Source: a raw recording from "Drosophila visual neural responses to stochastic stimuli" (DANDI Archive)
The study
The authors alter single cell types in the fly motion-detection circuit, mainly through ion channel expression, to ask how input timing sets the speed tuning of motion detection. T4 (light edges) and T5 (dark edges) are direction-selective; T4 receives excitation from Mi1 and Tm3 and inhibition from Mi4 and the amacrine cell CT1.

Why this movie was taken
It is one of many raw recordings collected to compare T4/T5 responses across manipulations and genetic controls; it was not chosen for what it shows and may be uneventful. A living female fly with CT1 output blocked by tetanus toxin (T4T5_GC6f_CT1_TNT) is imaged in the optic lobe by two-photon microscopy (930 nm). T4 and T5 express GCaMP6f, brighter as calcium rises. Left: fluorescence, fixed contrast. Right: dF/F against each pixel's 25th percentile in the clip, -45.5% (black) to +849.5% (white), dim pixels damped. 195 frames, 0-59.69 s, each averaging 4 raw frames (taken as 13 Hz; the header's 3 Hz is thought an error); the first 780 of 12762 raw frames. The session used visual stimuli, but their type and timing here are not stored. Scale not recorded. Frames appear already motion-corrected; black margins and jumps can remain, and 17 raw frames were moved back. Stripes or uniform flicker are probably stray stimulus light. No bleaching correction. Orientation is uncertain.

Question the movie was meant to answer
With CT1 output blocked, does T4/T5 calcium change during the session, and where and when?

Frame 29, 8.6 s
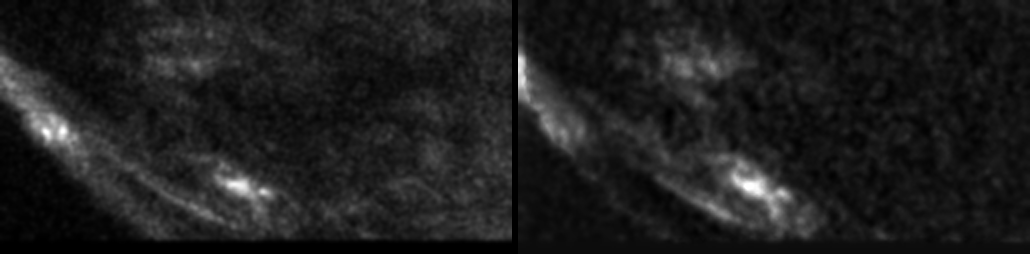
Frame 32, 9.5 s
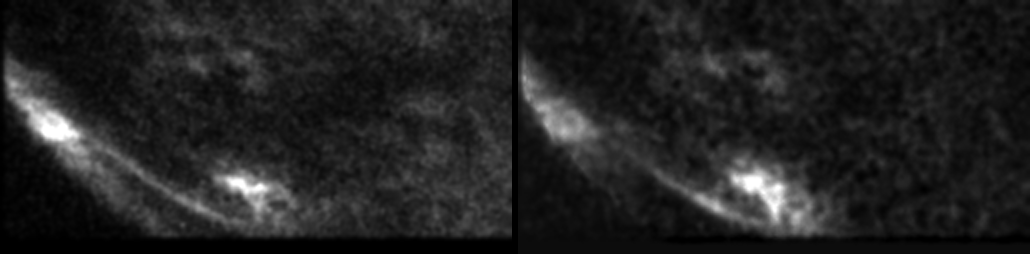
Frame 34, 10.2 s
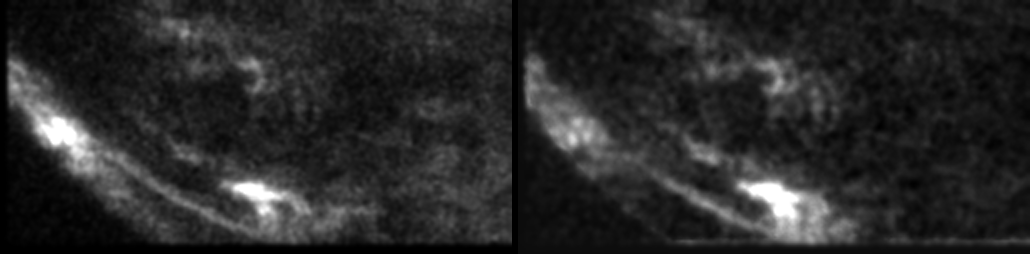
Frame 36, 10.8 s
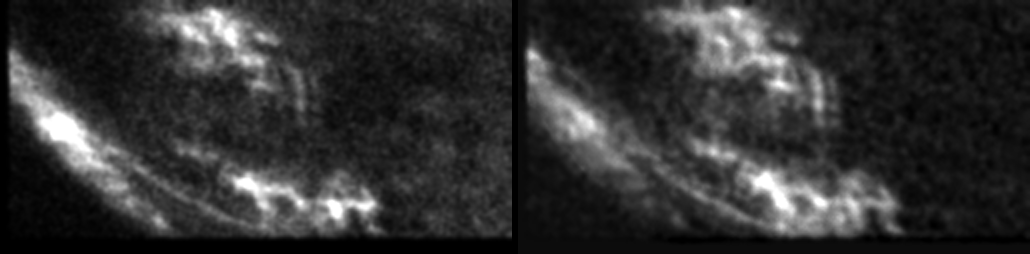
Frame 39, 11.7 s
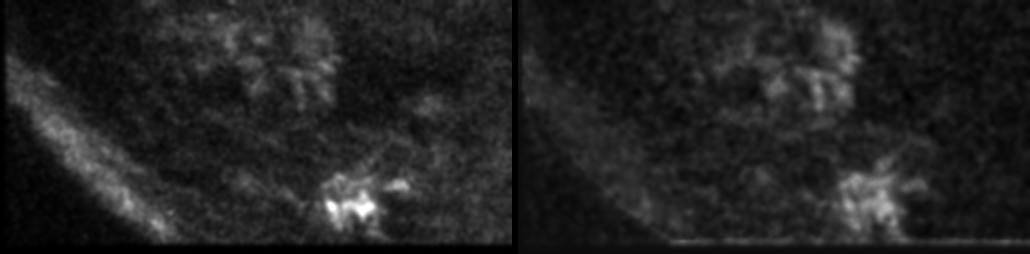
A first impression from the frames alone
The same weak deep patch opens all three strong responses, whichever way the later wave travels. Seen: a faint patch with a diagonal trail toward the band appears at essentially the same place at 8.3 s, 32.6-33.8 s and 57.2-57.8 s, before strong recruitment. It fades at 9.5 s and 58.8 s, and the surrounding deep neuropil then lights strongly at 10.8 s and 59.4-59.7 s, so activation there has two phases. In the second response the patch is lit for about 1.6 s before the main wave starts at the far side, so it is not simply the first column reached by that wave. The onsets are about 24.5 s apart. Inference: the early phase may report something direction-independent, such as stimulus appearance, a second edge, orthogonal subtypes or a poorly direction-selective ON response; the later phase would be the sweep. If CT1 inhibition normally suppresses the early phase, this is where its loss could show, but one fly cannot tell. The notes linked the 33 s loop to the first response but did not treat it as a common prelude.

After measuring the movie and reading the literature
A weak early patch precedes three motion responses
In one fly, all three strong motion-cell responses began with a weak glow at the same spot about when the screen started to brighten, before waves that ran in two opposite directions; a weaker early spot in one fly with CT1 intact suggests, without proving, that the block is not needed.

First, what could not be tested: there is no stimulus log, no matched imaging layer and no subtype label, so the cause and any role of CT1 are untested. The source paper could not be opened.

What is seen: in this CT1-blocked fly, a small strip of deep neuropil lights at frames 27, 107 and 186, before 3 of 3 strong T4/T5 responses. It dips and lights again with the wave: 44-20-63, 29-17-73 and 25-11-57 SD, the last cut by the clip's end. An ROI drawn from any one cycle predicts both others, 6 of 6 tests, at 9.5-20.3 SD against nulls of at most 1.9. The later wave runs one way in cycle 1 and the other in cycle 2; cycle 3 repeats cycle 1. In cycle 2 the patch leads the far-side start by about 1.5 s. That one event is the main evidence against the patch being simply the first place the wave reaches.

Limits: the window was chosen by eye. Over the whole field the early maps agree less (0.47-0.66), because the band and lower patch differ between cycles. Part of the cycle 1 fade is spread along the strip. A frame shift at 115-117 disturbs cycle 2's late phase.

Could processing have made it? Averaging four frames or smoothing by one pixel cannot create a local rise and dip lasting many averaged frames, and the dF/F baseline was not used. Projection is not involved, but a single plane cannot exclude z motion. The excerpt limits the sample to three cycles and cuts the third.

Timing: this fly's own dark corners show a bright-dark light cycle. Other flies put the rises near frames 26-28, 106-107 and 186-190, so the patch starts about when brightening starts. A moving light edge is inferred.

The reader's idea of an early phase not tied to direction is supported for two directions in one fly. The CT1 idea is not. A CT1-intact fly shows a weaker early spot in 3 of 3 cycles (6 of 6 held-out tests, one barely), though with a clear dip and relighting in only one. The Mi4 control passes 5 of 6 tests but is active before the rise. Neither of 2 other CT1-blocked flies nor the Mi1 control repeats it. So it is neither general to CT1 block nor clearly limited to it.

Nearest opened paper: blocking C2 or C3 releases T4 light-onset responses that controls nearly lack (PMC13211874). New here is only the fixed patch before opposite waves in one fly. Next: align all raw frames to the log by direction, in matched layers, with controls.

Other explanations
1. First columns reached by the sweep: FOR, fits cycles 1 and 3, where the wave starts on that side with band and lower patch. AGAINST, in cycle 2 (one event) the wave starts at the other end about 1.5 s after the patch. About 0.1 as a full account.
2. Orthogonal or opposite subtype in another layer, or a second edge: FOR, early and late pixels differ in cycles 1 and 3 (r 0.22, 0.26). AGAINST, 0.63 in cycle 2. Untested without the log. About 0.35.
3. Nondirectional ON onset response: FOR, timing with the light rise. AGAINST, the rise is gradual, and published control T4 hardly respond to full-field flashes. About 0.35.
4. Reflection or wide-field light onto the eye: untested, about 0.15.
5. z motion or registration: AGAINST, shifts at most 3 px and texture 0.87-0.96 in early phases. Texture falls to 0.87 during cycle 2's early phase, but activity also lowers it. About 0.03.
6. Stray light in the detector: AGAINST, local patch of 150-300 units against a 15-18 unit stray-light swing. About 0.02.
7. Lost CT1 inhibition creates the phase: FOR, strongest in a CT1-TNT fly. AGAINST, seen in 1 CT1-intact fly and absent in 2 of 2 other CT1-TNT flies; those absences are weak because layers differ. About 0.1. This overlaps with 2 and 3, so the figures are not exclusive.

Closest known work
Nearest: PMC13211874 (opened by passage; not read in full). GCaMP6f in T4/T5 axon terminals: controls hardly respond to full-field flashes; blocking C2 or C3 makes T4 of all layers respond strongly to light onset. C2 block raises responses far from the preferred direction, C3 block significantly at the null direction. Same: an ON response not tied to one direction, in flies with an inhibitory cell blocked. Differs: C2/C3 not CT1, known stimuli, many flies. Left as new: only a fixed deep patch leading opposite waves in one CT1-TNT fly, with an early spot in a CT1-intact fly.
PMC5047565 (opened by passage): T4/T5 terminals have direction-selective and 'non-selective' regions during diagonal gratings. Same: a region answering more than one direction. Differs: no two-phase time course, no CT1 block.
PMC8371135 (opened by passage): CT1, Tm2, Tm9 carry ON information to T5. Differs: inputs, no onset phase.
PMC5582866, PMC4978522 (abstracts only): preferred-direction enhancement and null-direction suppression.

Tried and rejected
- Leave-one-cycle-out, whole field: rec_15982537 passes 5 of 6; rec_15983087 and rec_15983425 each pass 1 of 6 (1.8 against 0.5; 4.7 against 0.3), not repeated in the other cycle; rec_15982548 0 of 6. rec_15983087's cycle 1 null is 17.3 and rec_15983425's cycle 2 null 8.0, so those tests are uninformative.
- Earlier one-way test: rec_15983087 0.5 and 0.3 (null 10.2), rec_15982548 -0.2 and -0.8 (null 3.5), rec_15983425 -1.4 and -0.3 (null 0.5), rec_15982537 2.2 and 1.8 (null 1.4).
- Automatic two-phase block scan: main 36 blocks shared by cycles 1-2, rec_15982688 6, rec_15982537 24 (activity widespread, frame jump at 27-28), others 0. Its nulls reach 43 blocks, so it was not relied on.
- Whole-field early-map correlations are weaker than the chosen window gives.
- rec_15982548 cycle 1 and 3 light-onset times were unreliable.
- Corrected after checking: the third light rise is about frame 186 or 190, not 182-184. The main fly's dark corner does show the light cycle, though not a clean rise.
- z displacement could only be judged by texture.

